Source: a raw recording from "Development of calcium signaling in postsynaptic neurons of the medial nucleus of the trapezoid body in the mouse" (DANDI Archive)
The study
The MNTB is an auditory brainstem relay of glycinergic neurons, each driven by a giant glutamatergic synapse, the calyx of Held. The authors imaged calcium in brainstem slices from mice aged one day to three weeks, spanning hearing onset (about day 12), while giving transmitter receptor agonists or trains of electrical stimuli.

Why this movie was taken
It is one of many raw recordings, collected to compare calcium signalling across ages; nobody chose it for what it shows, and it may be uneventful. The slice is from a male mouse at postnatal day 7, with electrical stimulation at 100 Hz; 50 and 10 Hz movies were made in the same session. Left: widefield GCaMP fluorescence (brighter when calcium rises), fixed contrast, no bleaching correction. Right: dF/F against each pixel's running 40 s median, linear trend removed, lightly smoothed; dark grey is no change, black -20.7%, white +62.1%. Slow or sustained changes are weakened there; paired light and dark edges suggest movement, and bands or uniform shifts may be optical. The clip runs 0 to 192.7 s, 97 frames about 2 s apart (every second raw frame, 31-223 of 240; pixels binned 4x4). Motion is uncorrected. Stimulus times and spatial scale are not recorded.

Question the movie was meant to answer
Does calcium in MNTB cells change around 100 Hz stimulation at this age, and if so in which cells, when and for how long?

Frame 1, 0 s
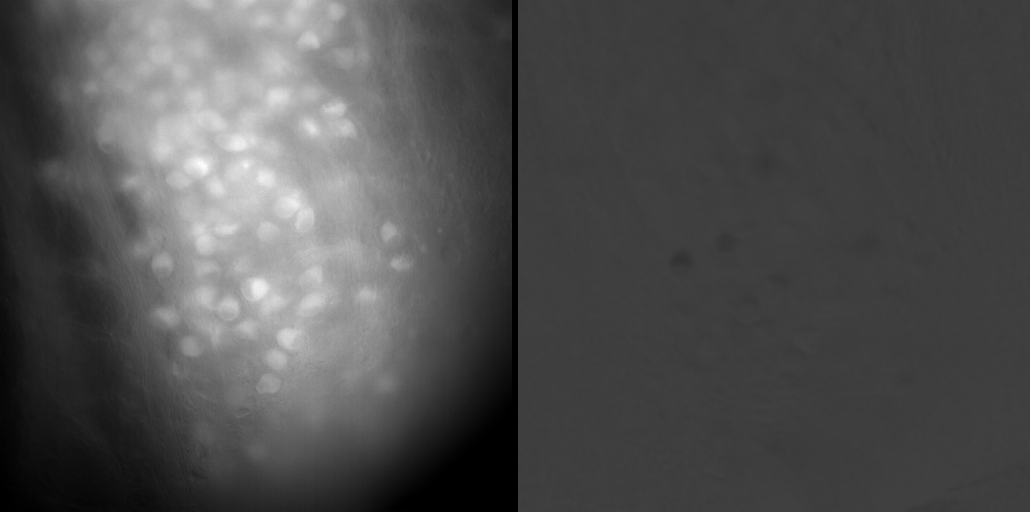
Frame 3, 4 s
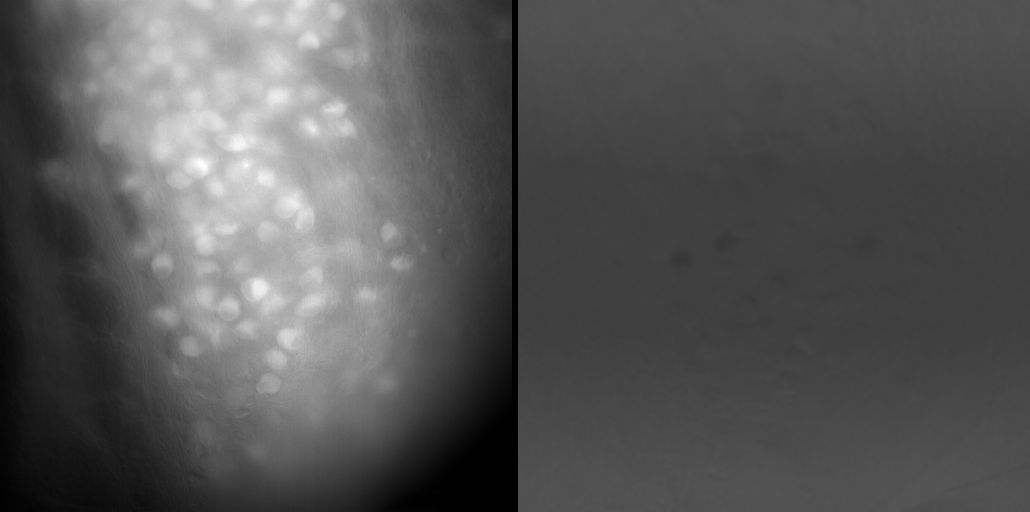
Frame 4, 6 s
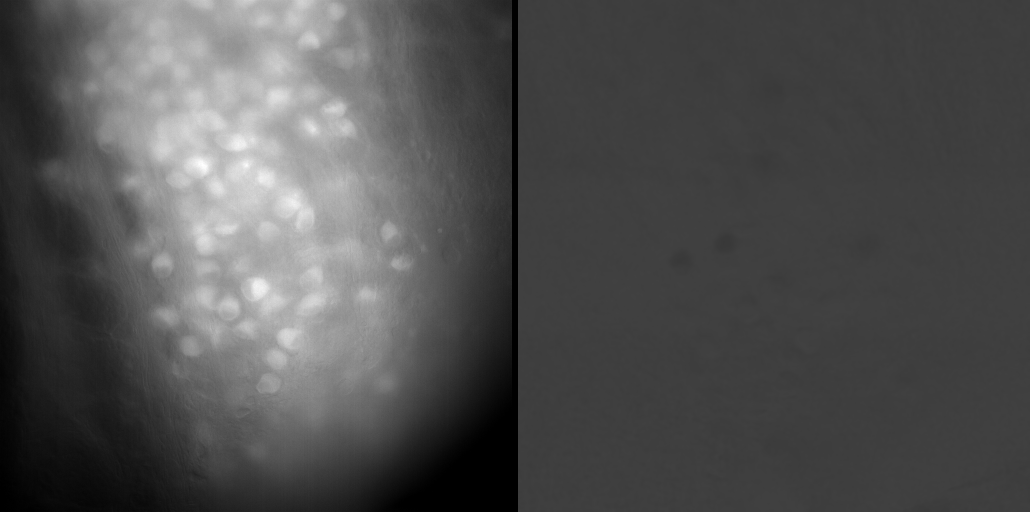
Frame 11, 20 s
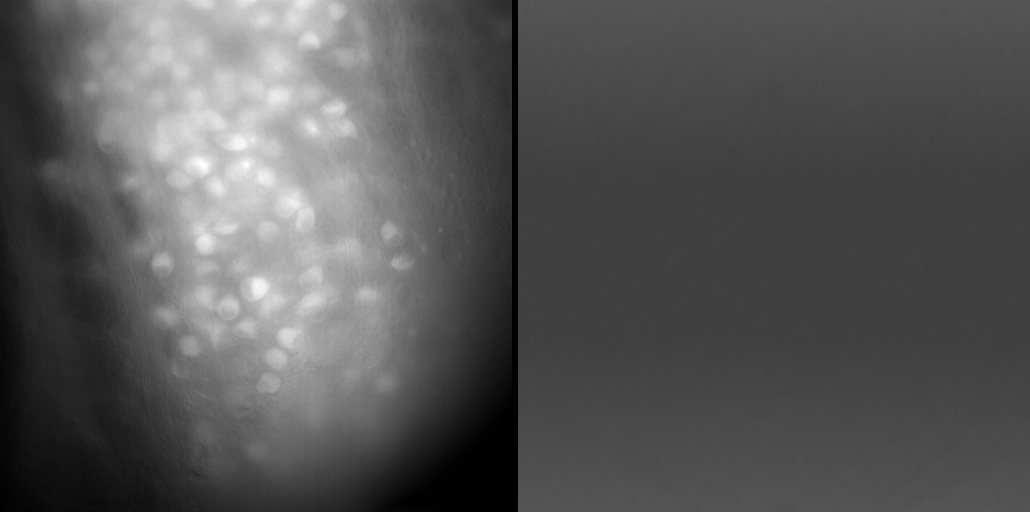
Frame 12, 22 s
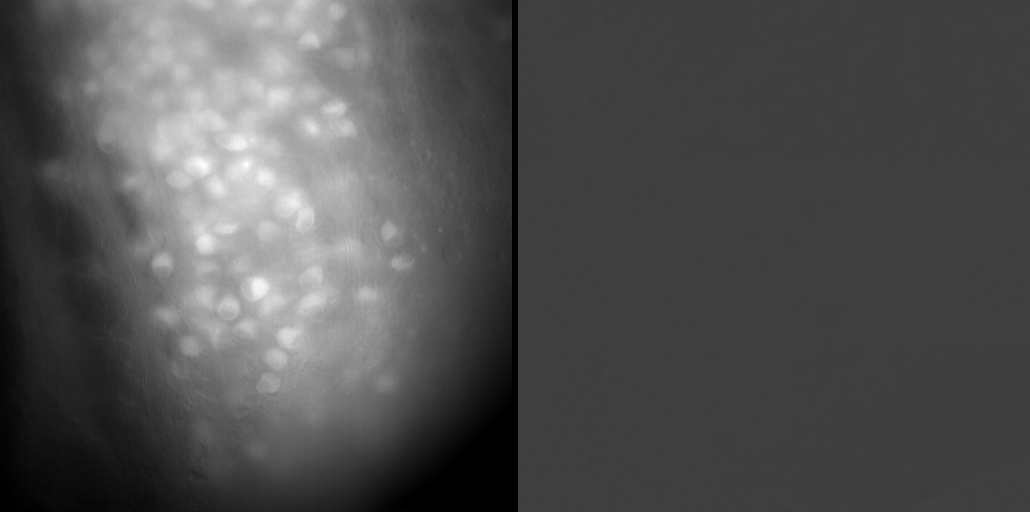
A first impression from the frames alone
Principal neurons shift one at a time into slow, long-lasting bright states. Seen: more than twenty somata (count from the notes) brighten by about 3 to 9% over 10 to 20 s or more, each on its own schedule, while most neighbours stay flat. They hold the level or decline over a minute or longer. The late lower-middle soma (151 to 169 s) and mid-nucleus soma (171 to 193 s) show it plainly in raw fluorescence. The onsets show no clear order across the nucleus. Established: a shared 100 Hz input should give a fast common rise, and GCaMP decays in seconds or less after brief entry. Inference: single-cell calcium set points are switching, through a plateau in spontaneous firing, store release, failing extrusion or slice stress. The background does not predict this, and the running-median dF/F hides most of it, so a standard analysis would miss it. Calcium-independent brightening is not excluded.

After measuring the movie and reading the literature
Single auditory neurons brighten slowly, one at a time
In a brain slice from a week-old mouse, 17 of 67 measured cell bodies in a sound-localising nucleus brightened, each at its own moment, over roughly 20 seconds and most then dimmed slowly, with 8 doing so before the apparent nerve stimulation and 9 after it.

Not tested, and needed: whether the signal is calcium, whether the cells are healthy, and what causes it. No second label, drug, viability dye or unstimulated slice was available.

MNTB principal neurons at P7 are driven by the young calyx of Held, so a 100 Hz train should give a fast rise shared by many cells. The movie contains one: soma and haze rise together by about 4-6% from 92-94 s, and similar steps occur near that time in the two other P7 movies and the P14 movie. Calling it the stimulus is inference.

Beneath it is a second behaviour. After registration and division by a local ring, 17 of 67 somata rise by more than 2% in 20 s outside the step, without local displacement, and 1 falls; 8 rises come before the step and 9 after, and 1 of 60 non-soma regions does the same. Looser counting gives 22 rises and 4 falls, one of the 22 being a fast transient. The median 10-90% rise is 23 s, and onsets show no spatial order. All 17 somata whose peak could be followed then faded, by 0.3-3.4 points per minute.

Focus drift is the main optical rival. Some evidence favours it: half-maximum soma area shrank in 6 of 6 cells, and regression on global shift leaves as many falls as rises. But refocusing should roughly conserve the total light around a cell. In 17 of 17 events it grew, by a median 3.55 times the core gain, against 1.02-1.34 for synthetic refocusing. Binning and every-second-frame sampling cannot create a rise spanning ten frames.

The two other P7 movies repeat it (6 of 46 and 5 of 49 somata, no falls). P21 is weak (2 of 8 and 1 of 29), and at P14 falls exceed rises, 6 to 4. I claim no age trend.

The observation is right. The interpretation is partly right: these are private slow elevations, but they decay, so transients fit better than switched set points. Living slow signalling and calcium loading in a stressed slice remain open; the response of elevated cells to the step does not decide.

The source averages 8-12 cells and, where read, does not mention unstimulated rises. The nearest paper opened reports slow spontaneous transients of up to 200 s in striatal slices; calcium-loaded neurons also accumulate in neonatal cortical slices. What is left as new is the occurrence in P7 MNTB.

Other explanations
1. Calcium-independent brightening, such as pH, autofluorescence or photoactivation (about 12%). For: no calcium-insensitive channel available. Against: private timing and in-focus contrast gain of mostly 1.2-1.7 fold.
2. Focus or z-drift (about 5%). For: lateral drift of 2-4 px, and half-maximum area shrank in 6 of 6 cells. Against: 17 rises to 1 fall, local shifts 0.35 px or less, and total light grew in 17 of 17 events where refocusing should roughly conserve it. A z-stack is still missing.
3. Delayed response to this movie's train (about 5% as sole cause). Against: 8 of the 17 strict events are centred before the step. The 50 Hz recording, numbered before it in the session, could still contribute.
4. Processing, display or bands (about 3%). The left panel is fixed contrast, binned 4x4, every second frame, with no projection or averaging over time; a 20 s rise spans about 10 frames, so the excerpting cannot create it, though it hides fast spiking. The running-median panel was not used. Saturation is 0.01%.
Phototoxicity is one form of slice stress; onsets do not accelerate (KS p=0.36), but dose was not varied.

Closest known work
Nearest, PMC3893197 (passages opened): spontaneous slow calcium transients in single putative neurons and astrocytes of acute mouse striatal slices, up to about 200 s, about 5% over a minute in neurons, TTX-resistant, store- and mGluR5-dependent. Same: slow, spontaneous, single somata. Differs: striatum, median duration 18 s, repetitive, multicellular synchrony, pharmacology done. Left as new: the occurrence in P7 MNTB, with slow rise and no detected order.
PMC11232372 (passages opened): P8-12 mouse neocortical slices in which GCaMP-filled, calcium-loaded neurons increase with incubation and do not respond to stimuli. Same: age, acute slice. Differs: cortex; the passages I read do not time a rise and decline in each cell.
PMC13679670 (source, opened): agonist- and train-evoked responses of these cells only.
PMC2637539 (not opened, abstract only): infra-slow oscillations in thalamic slices.

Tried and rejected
Global-shift regression as motion correction: 25 rises and 24 falls afterwards; counted as adverse, but not used because it adds drift to flat cells. Nuclear filling as a sign of dying cells: equal centre and edge gain, undecidable in widefield. Wave or spatial order: none. Loss of response in elevated cells: p=0.54 against later risers, p=0.015 against all others, confounded by haze. Stimulus as trigger: 8 of 17 precede it. Age trend: dropped. One control region (300,277) rose 5.2% at about 136 s; it may be an undetected dim cell, not checked. The bright object at the lower edge from about 96 s is probably debris or a bubble; it lies outside the measured area.

